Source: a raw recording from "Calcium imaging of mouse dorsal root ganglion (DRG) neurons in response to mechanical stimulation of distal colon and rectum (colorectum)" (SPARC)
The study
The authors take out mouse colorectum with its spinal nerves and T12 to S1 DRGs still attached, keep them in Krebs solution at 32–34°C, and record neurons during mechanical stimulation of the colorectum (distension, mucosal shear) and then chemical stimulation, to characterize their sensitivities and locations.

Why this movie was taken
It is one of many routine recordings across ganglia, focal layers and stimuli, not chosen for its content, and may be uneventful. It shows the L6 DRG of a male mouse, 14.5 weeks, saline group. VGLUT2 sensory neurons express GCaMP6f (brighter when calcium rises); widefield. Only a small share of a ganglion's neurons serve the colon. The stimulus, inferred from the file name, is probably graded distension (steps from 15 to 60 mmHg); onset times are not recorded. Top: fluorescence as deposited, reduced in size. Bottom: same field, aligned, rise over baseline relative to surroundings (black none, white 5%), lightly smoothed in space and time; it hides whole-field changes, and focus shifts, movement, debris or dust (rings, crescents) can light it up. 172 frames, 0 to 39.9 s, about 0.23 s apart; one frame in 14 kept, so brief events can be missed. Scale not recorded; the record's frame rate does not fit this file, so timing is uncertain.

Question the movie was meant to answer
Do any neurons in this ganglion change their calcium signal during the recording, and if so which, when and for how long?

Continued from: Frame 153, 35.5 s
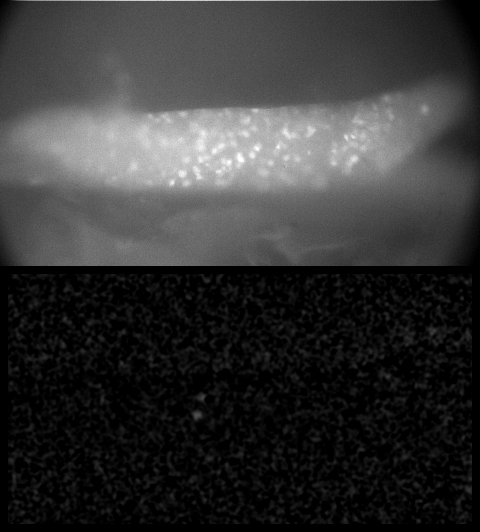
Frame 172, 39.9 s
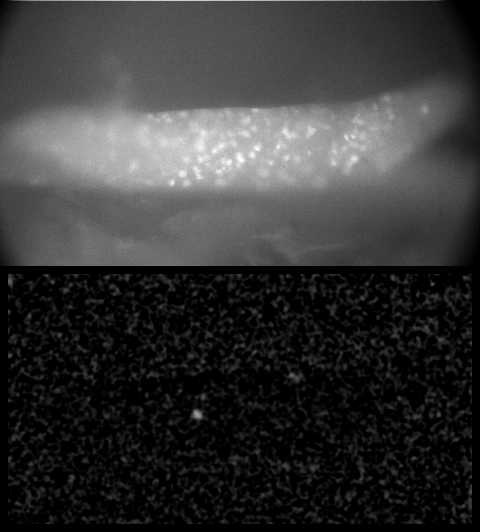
The ganglion ends mostly quiet, with a few local calcium rises instead of a return of the shared drive. The clearest is in the mid-ganglion, in the neuron of the adjoining pair that had begun firing again sporadically: it sinks at 35.9–36.2 s, returns by 36.4 s and, after another dip near 38.5 s, is brightest at 39.2–39.9 s, its soma by then about 5% above rest. Repeated rises in one compact place, in a cell that took part in the drive, favour spontaneous firing over slow focus drift. The weaker spot beside it, which I had followed since 25.9 s, is a separate place and stays nearly constant, as a slow drift in focus or brightness would, so it is not good evidence of firing.

Near the first cell, the cell that was so bright after the fourth phase fires again, rising from 37.6 s, peaking at 38.3 s and nearly gone by 39.9 s. A weaker spot touching it climbs from about 36 s to its own peak at 38.3 s, perhaps a neighbour, though an adjacent dark patch keeps movement possible there. A faint patch at 39.7–39.9 s lies on the later-recruited margin neuron and may be another weak burst.

Overall, a small set of neurons responded in four episodes until about 25 s. Their spacing and the tugs on the ganglion make stepped distension the likely drive, although no stimulus times are recorded.

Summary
DRG sensory neurons carry signals from peripheral tissue toward the spinal cord. Spikes that invade the soma open calcium channels, and GCaMP6f brightens while calcium stays raised. Most somata in this ganglion stayed near baseline. A small set rose in four episodes, about 0.5–5, 7–12, 13–18 and 20–25 s, with lulls near 6, 12.6, 19 and 26 s. One mid-ganglion-margin neuron and, less cleanly, the first and third tapering-end cells took part in all four. Others joined in turn: the margin neighbour and one mid-ganglion neuron from the second episode, the latter's adjoining neuron faintly in the second and strongly from the third, and an irregular second-cluster patch mainly in the last two. The plateaus lasted longer than the 1–2 s GCaMP6f needs to recover in these somata (PMC6513768), which suggests sustained firing. The whole ganglion jumped slightly as the second, third and fourth episodes began and snapped back as the fourth ended. Two tapering-end cells kept another schedule and outlasted the drive. No fifth shared episode came, but one of the adjoining pair and the later margin neuron stayed sporadically active.

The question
Yes, for some neurons. The margin pair is the best case, being compact and also clear in the unprocessed fluorescence: one rose about 8% in all four episodes, the other 10–18% at about 7–12, 14–18.5 and 20–25.5 s (8.2, 18.4 and 24.7 s, against quiet at 0.0 s), then stayed about 6% above its first level. The mid-ganglion pair (about 7%; 18.4, 24.7 s), the cell between the third cell and second cluster (intermittent from 5.8 to about 34 s, up to 11%) and the cell beside the first (about 15%, 24.7–30 s, again near 38 s) are also very likely. Movement does not explain these: the ganglion's jumps were far smaller than a soma and changed direction between episodes, while about sixty bright resting somata showed no average change. The first and third cells are probable; the second-cluster patch may be overlapping somata, and the glow near the tip may be movement. Durations depend on an uncertain frame rate. The pattern matches the published protocol of four 5 s steps, 15, 30, 45 and 60 mmHg (PMC6513768), and two other distension recordings of this ganglion show four similar bouts with jumps, while two shear recordings do not. The drive was therefore very probably distension, though without stimulus times the pressure at each episode is inferred.

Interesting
1. Recruitment grew from episode to episode. If the episodes are rising pressures, the cells active in all four behave as low-threshold afferents, and those joining later as higher-threshold ones, which in this preparation need 30 mmHg or more (PMC6513768). I am fairly sure of the order, less of the cause, because pressure and history rise together. Giving the steps in shuffled order with a recorded pressure trace would separate them. Contraction is unlikely, since the published bath contains nifedipine.

2. The later-recruited margin neuron was silent in the first episode, lagged its neighbour by about a third to half a second in the other three, was weaker in the third, and never fully returned to baseline. In another distension recording the same place was again almost silent in the first bout, strong in the second and weaker in the third, and fired after the fourth; it was also active in shear recordings. It may be a high-threshold afferent with afterdischarge, or one with additional background firing. Confidence is moderate in the pattern, low in the class. Longer rests between steps, and recordings without stimulus, would tell.

3. Two tapering-end cells fired out of step with the others. The one beside the first rose as the ganglion snapped back, yet its place is active during the bouts in two other distension recordings, so it may signal distension but linger, or respond to release. The other fired in repeated bursts around and after the episodes, as a spontaneously active cell might. Confidence is moderate that they differ, and low as to why. Retrograde tracing from the colon, and cutting the peripheral nerve, would test this.

